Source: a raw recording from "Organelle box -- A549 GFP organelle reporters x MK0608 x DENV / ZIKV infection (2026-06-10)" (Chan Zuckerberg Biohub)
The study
Live A549 human lung adenocarcinoma cells, each well with one GFP organelle marker and one mCherry virus reporter, are imaged with or without dengue or Zika virus, and with MK-0608 (an inhibitor of viral genome replication) or its solvent DMSO. With this marker, the conditions are uninfected and Zika-infected, each with DMSO or 30 µM MK-0608.

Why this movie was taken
It is one of 16 fields of well C6, Zika virus with DMSO; nobody chose it for what it shows. Top left: GFP-G3BP1 (stress granule marker), maximum projection that may not span the whole cell depth. Top right: label-free phase, one plane. Bottom left: mCherry pAL17, a ZIKV translocation sensor; from general knowledge, such sensors are anchored in the endoplasmic reticulum and by design move to the nucleus once cut by the viral protease. Bottom right: merge, GFP green, mCherry magenta. Spinning disk; 0.352 µm per pixel; gamma 0.7, fixed contrast, bright parts can saturate; no bleaching, drift or focus correction. Four frames, at 0, 6, 12 and 18 h after the first, which came a few hours after virus addition; dose not given. Cells may move, divide or detach unseen between frames.

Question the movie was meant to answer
Do the distributions of G3BP1 and the sensor, and the cells' appearance, change over 18 h with Zika virus and no antiviral, and if so when and in which cells?

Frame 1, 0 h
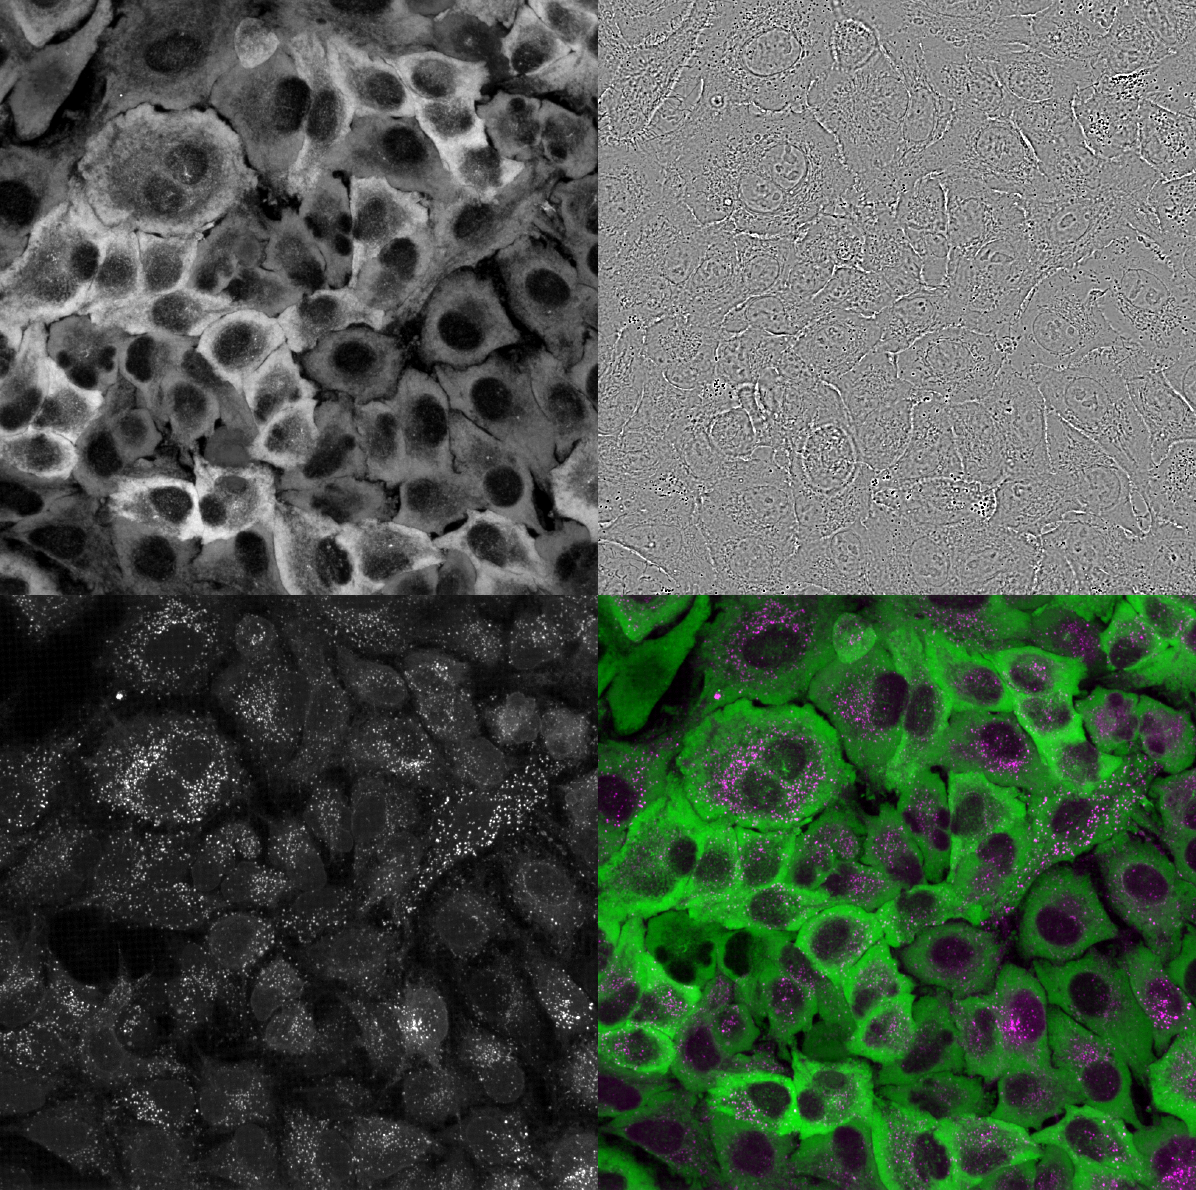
These A549 cells form a nearly confluent epithelial layer a few hours into Zika exposure, and none yet shows a clear sign of infection. Zika's RNA genome is translated at the endoplasmic reticulum, where the viral protease cuts the polyprotein and the virus then builds its replication sites. The sensor exploits that step: cleavage should free mCherry to enter the nucleus. G3BP1 reports the host's side. This RNA-binding protein is dispersed in unstressed cytoplasm and condenses with stalled mRNAs into stress granules when translation initiation is blocked, for instance after PKR detects double-stranded RNA. In other studies Zika often suppresses these granules, so their absence would not rule out infection. DMSO leaves replication unchecked here.

G3BP1 now fills the cytoplasm smoothly and is largely excluded from nuclei, without obvious stress granules; its cell-to-cell differences probably reflect reporter expression. The sensor lies in a weak haze and many puncta, often beside the nucleus. The puncta are not a typical ER network and may be lysosomes holding degradation-resistant mCherry, or aggregates; uninfected cells carry them too, so they are not viral. Nuclei hold about as much sensor as their cytoplasm (median ratio 1.1), which matches uninfected wells and is therefore baseline. A few cells express almost no sensor and cannot report infection. Most cells are spread and attached; a rounded one without a nuclear outline is probably dividing. A giant binucleate cell and several with lobed or multiple nuclei fit this aneuploid tumour line, and lobed nuclei are as evident in uninfected wells.

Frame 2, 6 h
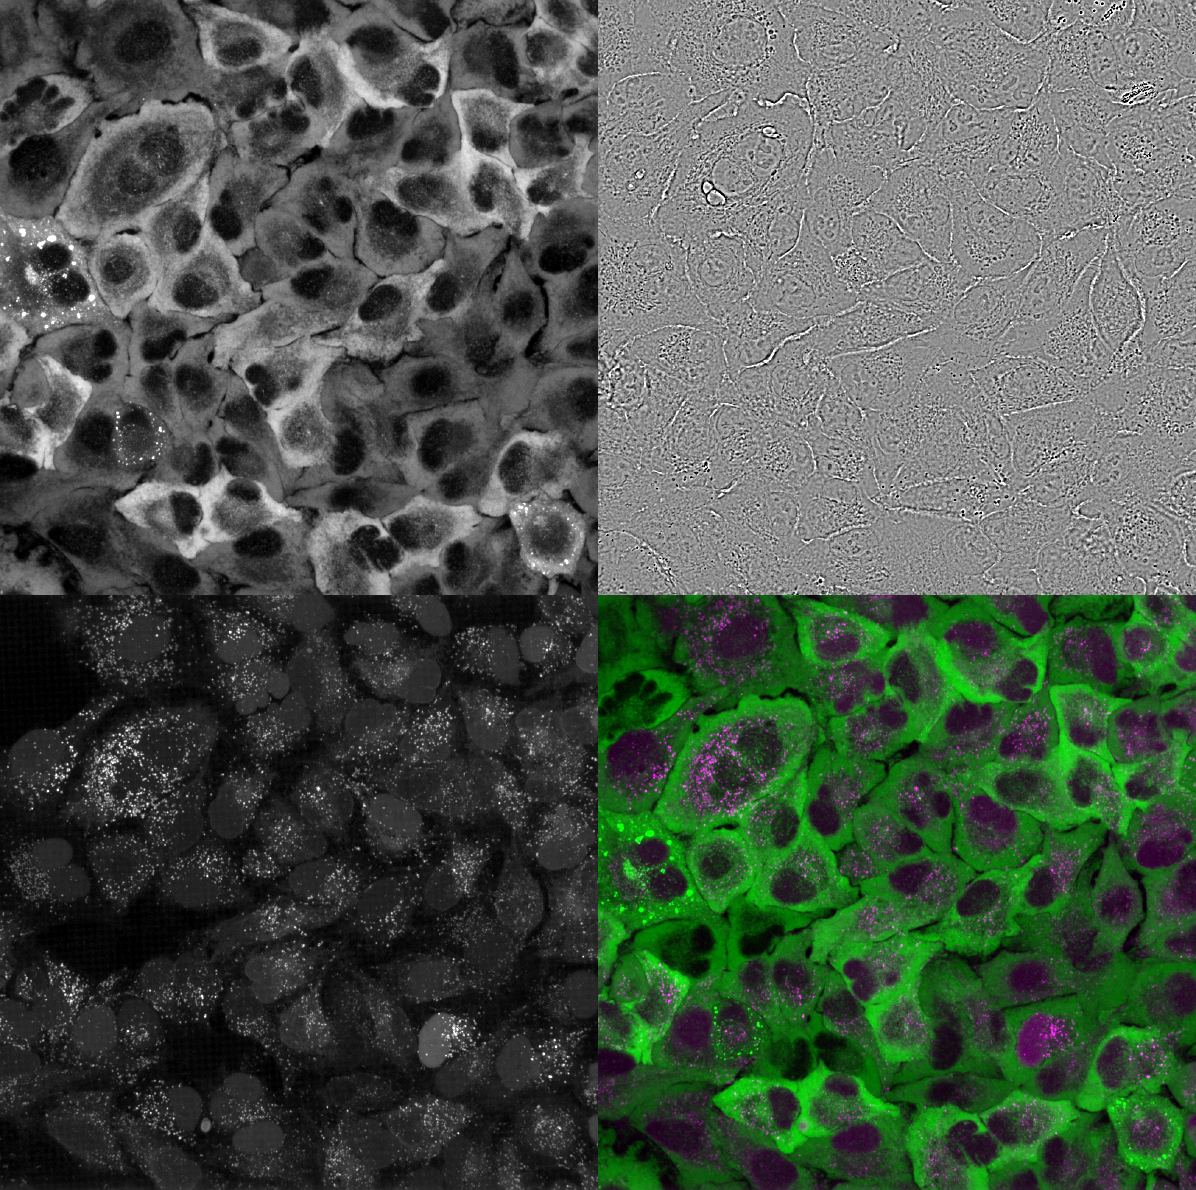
Zika's protease is probably now active in many of these cells: the sensor fills numerous nuclei evenly and above the level of the surrounding cytoplasm, as expected if cleavage has released mCherry from the ER. Nearly half of the measured nuclei hold at least 1.5 times the sensor of their cytoplasm, up from about 15% at 0 h, whereas in uninfected wells the share stays at 10–20%, so leaky cleavage or the passage of time does not explain it. The shift is still partial, with a median ratio near 1.4. The strongest nucleus belongs to a cell that already held bright perinuclear sensor at 0 h, so expression level also sets the brightness. The puncta persist, and the giant binucleate cell's nuclei remain no brighter than its cytoplasm.

Only three cells have condensed G3BP1 into granules, probably stalled mRNAs after PKR sensed viral RNA; uninfected cells show at most small perinuclear specks. A binucleate cell has large granules, a small cell has a ring of fine ones around its nucleus, and a third has granules scattered through bright cytoplasm. The first two also have sensor-positive nuclei, but most sensor-positive cells, including the brightest, keep G3BP1 smooth. That fits viral suppression of granules, a stress response that lags the protease, or brief granules missed between frames. The layer stays spread and attached, without obvious cell death.

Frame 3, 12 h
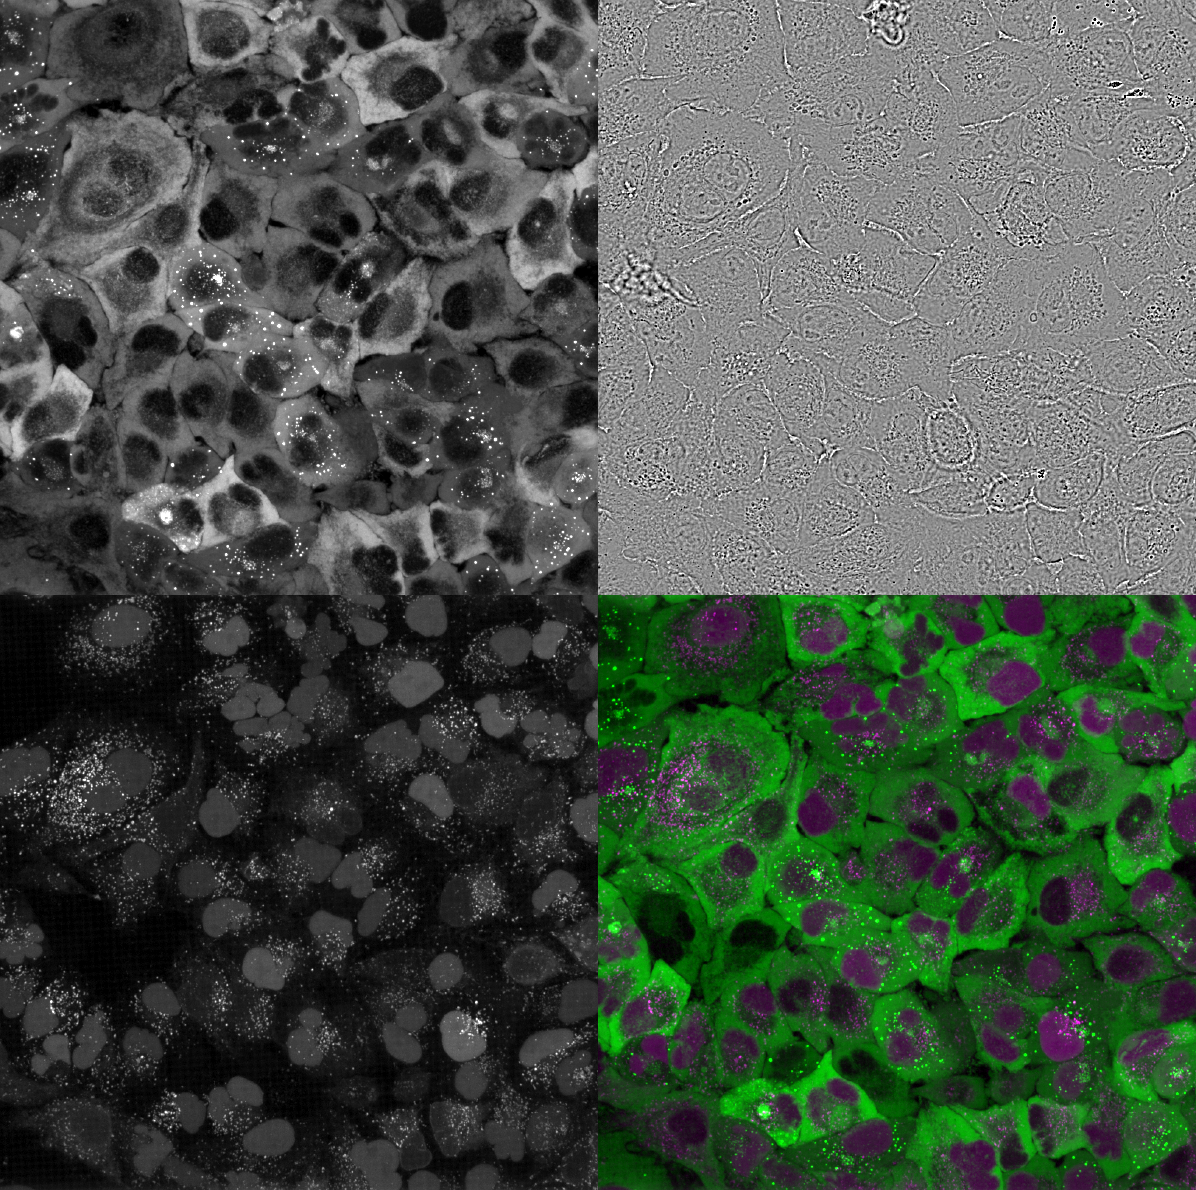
Infection has probably advanced across much of the layer, and the host response now follows the sensor. Cleaved sensor is moving out of the cytoplasm as well as into nuclei: the cytoplasmic haze has faded while most nuclei shine, so the median nucleus holds about three times its surroundings instead of 1.4. Uninfected cells stay near 1 at this time and Zika-exposed cells under MK-0608 only reach about 1.4, which ties the shift to viral replication. G3BP1 has condensed in at least 25 cells instead of three. The cell with the brightest nucleus, smooth at 6 h, now has granules, so the smooth G3BP1 of many sensor-positive cells then partly reflected timing rather than lasting suppression. Some strongly positive cells are still smooth, and the giant binucleate cell's nuclei now hold four to five times its cytoplasmic sensor while its G3BP1 is undisturbed.

Many responding cells hold G3BP1 in two places: round granules scattered through the cytoplasm, likely stress granules, and a tight cluster, disc or ring beside or in a dent of the nucleus, occasionally without scattered granules. Uninfected cells have at most small specks there. In other cells Zika builds a ring-shaped replication compartment around the centrosome at the nuclear edge [PMC13517270], and G3BP1 colocalises with double-stranded RNA [PMC6613768], so these bodies may mark that compartment, but viral RNA is not labelled.

Two shrunken, irregular bodies, probably dying cells, have appeared. One lies where the large-granule binucleate cell was, though its identity is uncertain.

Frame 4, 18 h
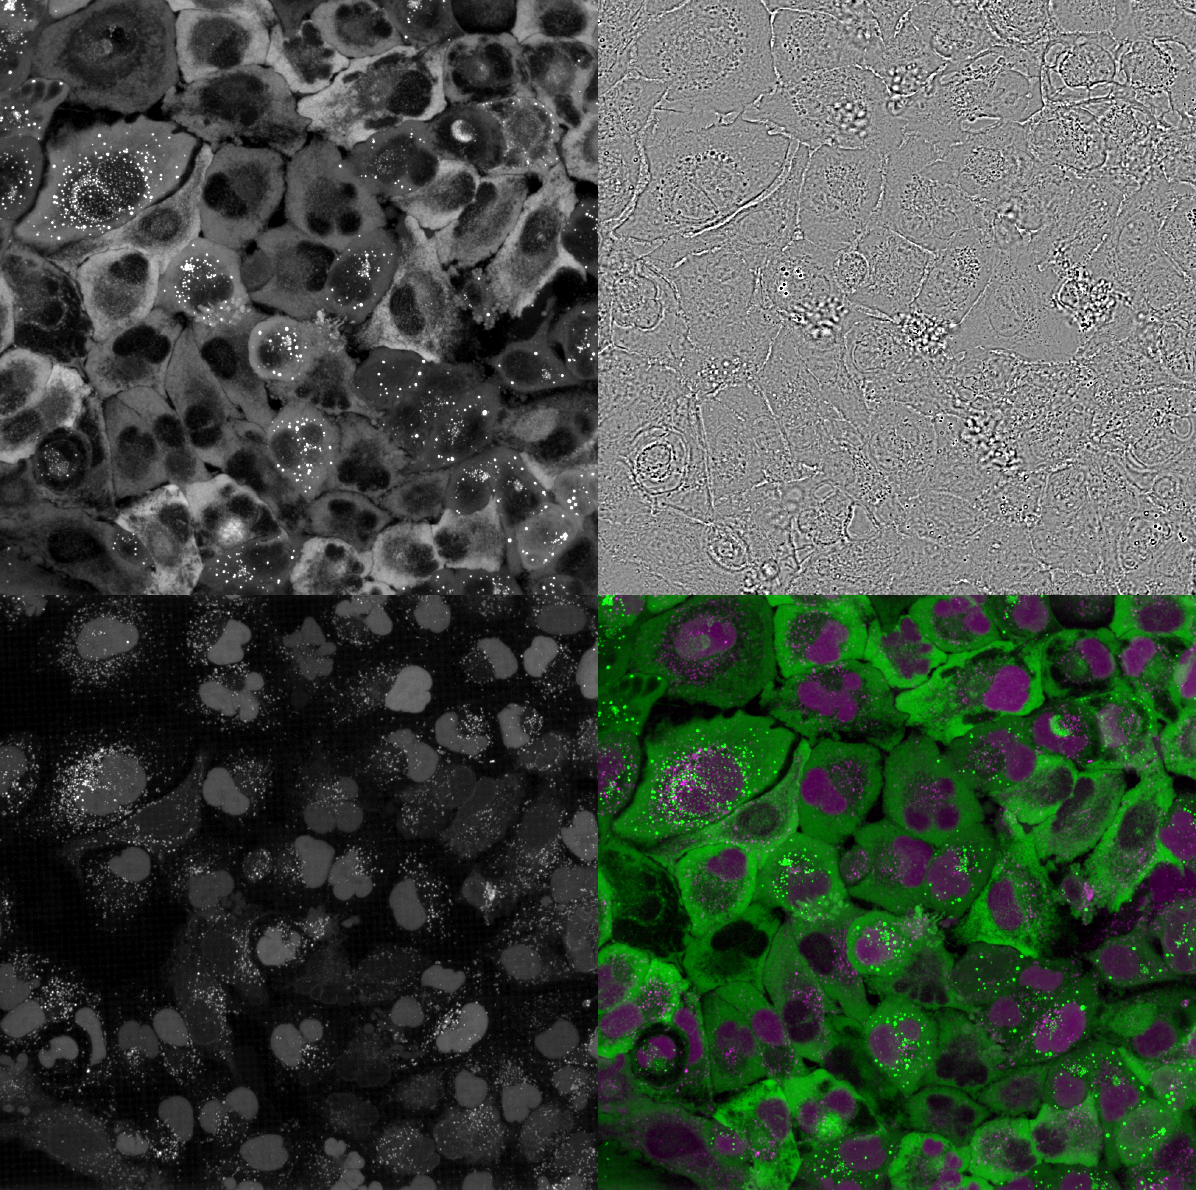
Cell death has probably now joined the stress response. Bubbly clusters like blebbing, fragmenting cells, two at 12 h, now number at least six, and gaps open between neighbours; in one gap, a blebbing body sits close to where a spread cell lay at 12 h. Some blebs contain G3BP1, and one cluster abuts a granule-bearing cell. Apoptosis is likely, but no death marker is present. Uninfected wells show few such clusters, yet another Zika field of this well also has only a few, so the link to Zika is plausible rather than shown.

The giant binucleate cell, smooth until 12 h, has condensed G3BP1 into dozens of granules, mostly around its nuclei. Sensor was already in those nuclei at 12 h and has risen further, so in this one cell the order is clear: protease activity first, condensation up to six hours later. The total of granule-bearing cells stays near its 12 h level, at least 25, probably because new responders offset cells that dissolved granules or died. Nuclear sensor also changes little overall, with a median near 3.7 times the cytoplasm, and a minority of nuclei remain at baseline. One of the most strongly sensor-positive cells remains free of granules, so protease activity and granules are not tightly coupled. G3BP1 is excluded from clear pockets in the cytoplasm of several cells, probably vacuoles.

One whole cell sits in a vacuole-like ring beside its neighbour's crescent nucleus. It still has an intact, two-lobed, sensor-filled nucleus and G3BP1 granules, so a neighbour may have engulfed an infected cell, or a living one may have entered it.

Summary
Zika translates its genome at the endoplasmic reticulum, where its protease cuts the viral polyprotein and, by design, frees the sensor to enter nuclei. Double-stranded viral RNA can activate PKR, stall translation and condense G3BP1 with mRNAs into stress granules, although in other studies Zika often suppresses them; in Huh7 liver cells only about 10% of infected cells had them at 24 h [PMC6613768].

At 0 h the A549 layer was nearly confluent, G3BP1 was smooth, and nuclei held about as much sensor as their cytoplasm. By 6 h the median nucleus held 1.4 times its cytoplasm, but only three cells had granules. By 12 h the ratio was about 3.3 as the cytoplasm emptied and nuclei filled, at least 25 cells had granules, many with a body beside the nucleus, and two probable dying cells had appeared. At 18 h the ratio was about 3.7 and the number of granule-bearing cells similar, now including the giant binucleate cell, while at least six blebbing clusters and new gaps suggested cell death. The likely order is protease activity, host stress response, then death, with wide variation between cells.

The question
Yes, all three change. The sensor becomes nuclear in many cells by 6 h and in most by 12 h, then changes little; a minority of nuclei stay at baseline at 18 h, and a few cells barely express the sensor. G3BP1 condenses in three cells at 6 h and at least 25 at 12 and 18 h, often but not always in sensor-positive cells. Blebbing bodies appear at 12 h and increase at 18 h. Comparison fields support a viral cause for the first two: uninfected cells, with DMSO or MK-0608, keep a ratio near 1 and show no scattered granules at 18 h, while a Zika field with MK-0608 reaches only about 1.9 at 18 h, with a handful of granule-bearing cells, so the drug delays rather than abolishes the changes. A second Zika field with DMSO repeats them. The death is less secure, because that second field has only a few blebbing clusters. Few wells were compared, and six-hour gaps blur onset and cell identity.

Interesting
1. The giant binucleate cell separates two steps. Its nuclei are at baseline at 6 h and hold four to five times the cytoplasmic sensor at 12 h, yet its G3BP1 condenses only by 18 h. Granules may need more viral RNA than detectable protease activity does, or the virus may hold them back at first. Confidence in the order is high for this cell and low as a general rule. Imaging every 10–15 minutes with tracking, plus phospho-eIF2α staining, would test it.

2. G3BP1 clusters, discs and rings sit beside or in dents of nuclei at 12 and 18 h, while uninfected cells have at most small specks there. They could be the ring-shaped replication compartments that Zika builds around the centrosome [PMC13517270], recruiting G3BP1, or granules gathered near the centrosome. The pattern is clear; its meaning is uncertain. Staining for double-stranded RNA, NS3 and TIA1, with and without MK-0608, would separate these.

3. At 18 h a whole cell, with an intact sensor-filled nucleus and G3BP1 granules, lies in a ring beside a neighbour's crescent nucleus. The neighbour may have engulfed an infected cell, perhaps taking in viral material, or a living cell may have entered it. Confidence is moderate for one cell inside another and low for the mechanism or any transfer. Z-stacks with membrane, LAMP1 and caspase-3 labels, and viral RNA detection, would test these.

